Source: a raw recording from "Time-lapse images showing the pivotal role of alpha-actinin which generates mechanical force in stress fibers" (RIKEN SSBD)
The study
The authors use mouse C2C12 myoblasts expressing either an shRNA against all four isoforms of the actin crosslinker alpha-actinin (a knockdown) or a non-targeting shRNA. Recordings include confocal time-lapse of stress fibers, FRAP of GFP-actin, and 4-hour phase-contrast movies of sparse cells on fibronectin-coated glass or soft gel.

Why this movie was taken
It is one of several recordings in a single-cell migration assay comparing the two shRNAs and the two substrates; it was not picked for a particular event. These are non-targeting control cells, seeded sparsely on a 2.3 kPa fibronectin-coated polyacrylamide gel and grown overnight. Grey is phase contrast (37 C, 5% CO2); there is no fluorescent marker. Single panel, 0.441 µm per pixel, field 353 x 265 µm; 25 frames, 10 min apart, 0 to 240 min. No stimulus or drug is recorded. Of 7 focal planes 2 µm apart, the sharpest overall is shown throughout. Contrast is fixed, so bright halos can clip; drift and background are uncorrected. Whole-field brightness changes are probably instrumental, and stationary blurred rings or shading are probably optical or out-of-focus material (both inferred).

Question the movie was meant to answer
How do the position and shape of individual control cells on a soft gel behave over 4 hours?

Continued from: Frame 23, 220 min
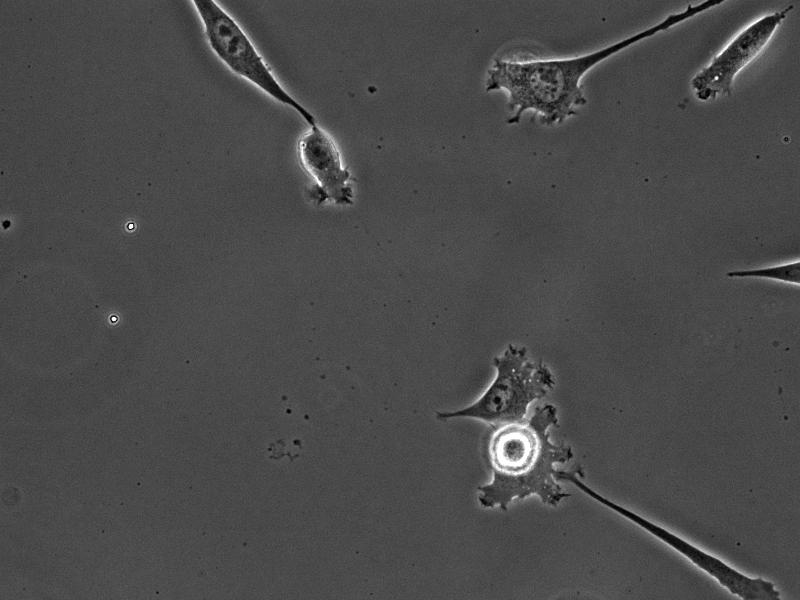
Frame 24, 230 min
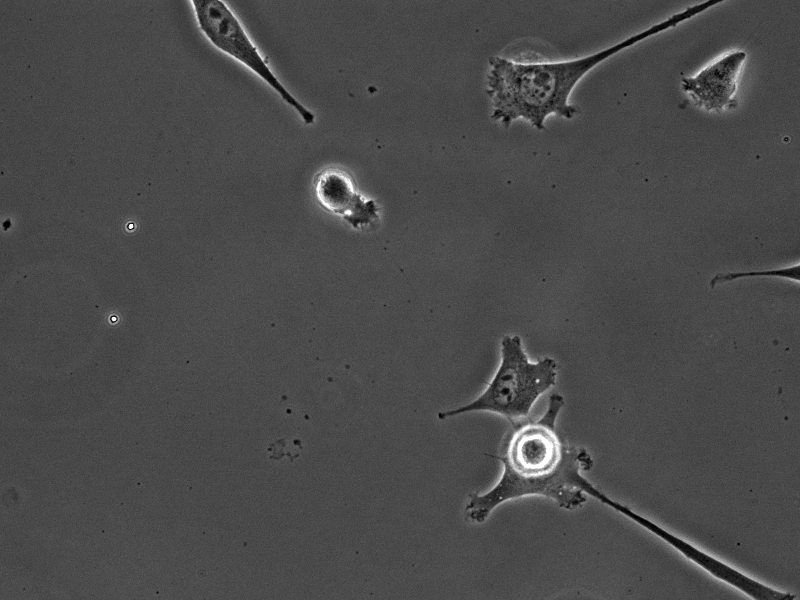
The lower spindle has broken free of the upper spindle. The upper spindle's tip recoiled only about 3 µm and now ends in a blunt knob, so it was probably anchored to the gel as well as to its neighbour. The lower spindle took the recoil: its rear came in about 20 µm and its body rounded behind a still-ruffling front that gained roughly 14 µm. The upper spindle's nucleus backed off another 8 µm, so both cells parted, still consistent with contact inhibition.

The earlier division's lower daughter split its front into two lobes with a taut edge between them. Its nucleus advanced about 6 µm while its process held. The large cell's flattened daughter became arm-shaped, and its body now looks continuous with the abandoned process. That weakens the idea of permanent loss, although overlap could look the same. Its sister is still round 50 min after cleavage.

Near the field edge, another cell's tail retracted about 30 µm as its opposite end broadened into ruffles.

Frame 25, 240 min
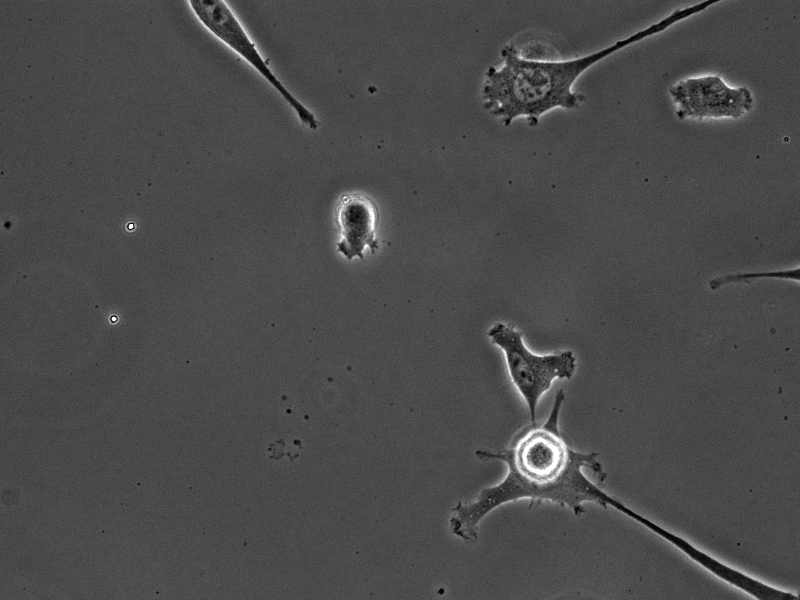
The earlier division's lower daughter has released the process that held through 220 and 230 min, so that anchor was temporary. The process retracted more than 30 µm into the body, probably under myosin tension. Both front lobes gained about 8 µm and the nucleus followed by about 10 µm. A new thin tail tapers toward the round sister, whose halo hides its end, so the last contact there may now be the rear anchor.

The lower spindle kept leaving the upper spindle but turned. Its body and spiky front each moved about 16 µm, and the body is less rounded, so it is re-adhering. The upper spindle's knob re-extended about 5 µm, so the parting did not silence that end.

The large cell's flattened daughter lengthened its main arm by roughly 10 µm. A fine spike became a ruffled side arm, which could instead belong to the still-round sister. Body and old process remain apparently continuous, further weakening the idea of permanent loss.

Over four hours, these control cells repeatedly lost and rebuilt polarity.

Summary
These C2C12 myoblasts probably move by balancing actin-driven protrusion against myosin II pull on integrin adhesions, although phase contrast shows only the resulting shape changes. On this soft gel, elongated cells often moved in bursts. An end snapped in by roughly 45–65 µm within one interval (first spindle by 10 min, upper spindle at 80, lower at 110), in keeping with the abrupt tail retractions known in fibroblasts [PMC10881163]. The upper and lower spindles then hauled their rounded bodies toward a long anchored process (80–150 min), and crawling resumed as protrusion caught up and the cells re-adhered. Polarity was temporary: long processes I first read as tails became anchors, and fronts collapsed or turned.

Two cells divided. The first spindle rounded at 50–60 min and was cleaved by 70; its daughters were spreading by 100 and clearly separate by 170. The large cell lost its nucleoli at 140–150 min, rounded at 160 and had split by 180, keeping its long process attached; one daughter spread while its sister was still round at 240. The upper and lower spindles, in contact by 190 min, had parted by 230.

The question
The movie answers this clearly in description but only partly in numbers. Position changed in bursts and turns: the lower spindle's nucleus ended roughly 115 µm from its start after a longer, reversing path, while the large cell's moved about 60 µm by 150 min, before rounding. Shape cycled between long spindle, rounded body with a process, compact ruffled cell and mitotic sphere (compare 0, 100, 150, 170 and 240 min). Few cells, two divisions, cell contacts, exits from the field and uncertain identities in overlapping cells limit any average. Without the knockdown or glass recordings, the movie cannot show which behaviours depend on alpha-actinin or softness.

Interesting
1. The large cell's long process outlasted mitosis. It ruffled by 190 min, seemed cut off by 200 and looked continuous with a daughter again by 230. It could be a cytoplasmic fragment that re-fused, a thread too thin to see may have persisted, or overlap could mimic rejoining. In another recording of control cells, a dividing cell also kept long beaded processes and its daughters took them over without a visible break. I am sure that the process persisted, unsure about severing and fusion. A membrane marker plus photoactivated cytoplasmic GFP would test exchange.

2. That division's daughters re-adhered unequally: one spread by 190 min, its sister was still round at 240, about an hour after cleavage. Both daughters of the first division, and of the one in the other control recording, were spreading within about 30 min. Inheriting the adherent process may help one daughter, or the sister may lack gel contact because it sits on its neighbour. The delay is clear, its cause a guess. Paxillin-labelled confocal stacks, and laser-cutting the process before cleavage, would test this.

3. Long processes served as anchors for polarity reversal (80–150 min). Adhesions at the process may outlast those opposite. I am confident of the movement, less so of the mechanism. Traction force microscopy with labelled paxillin, with and without myosin II inhibition, would test it.

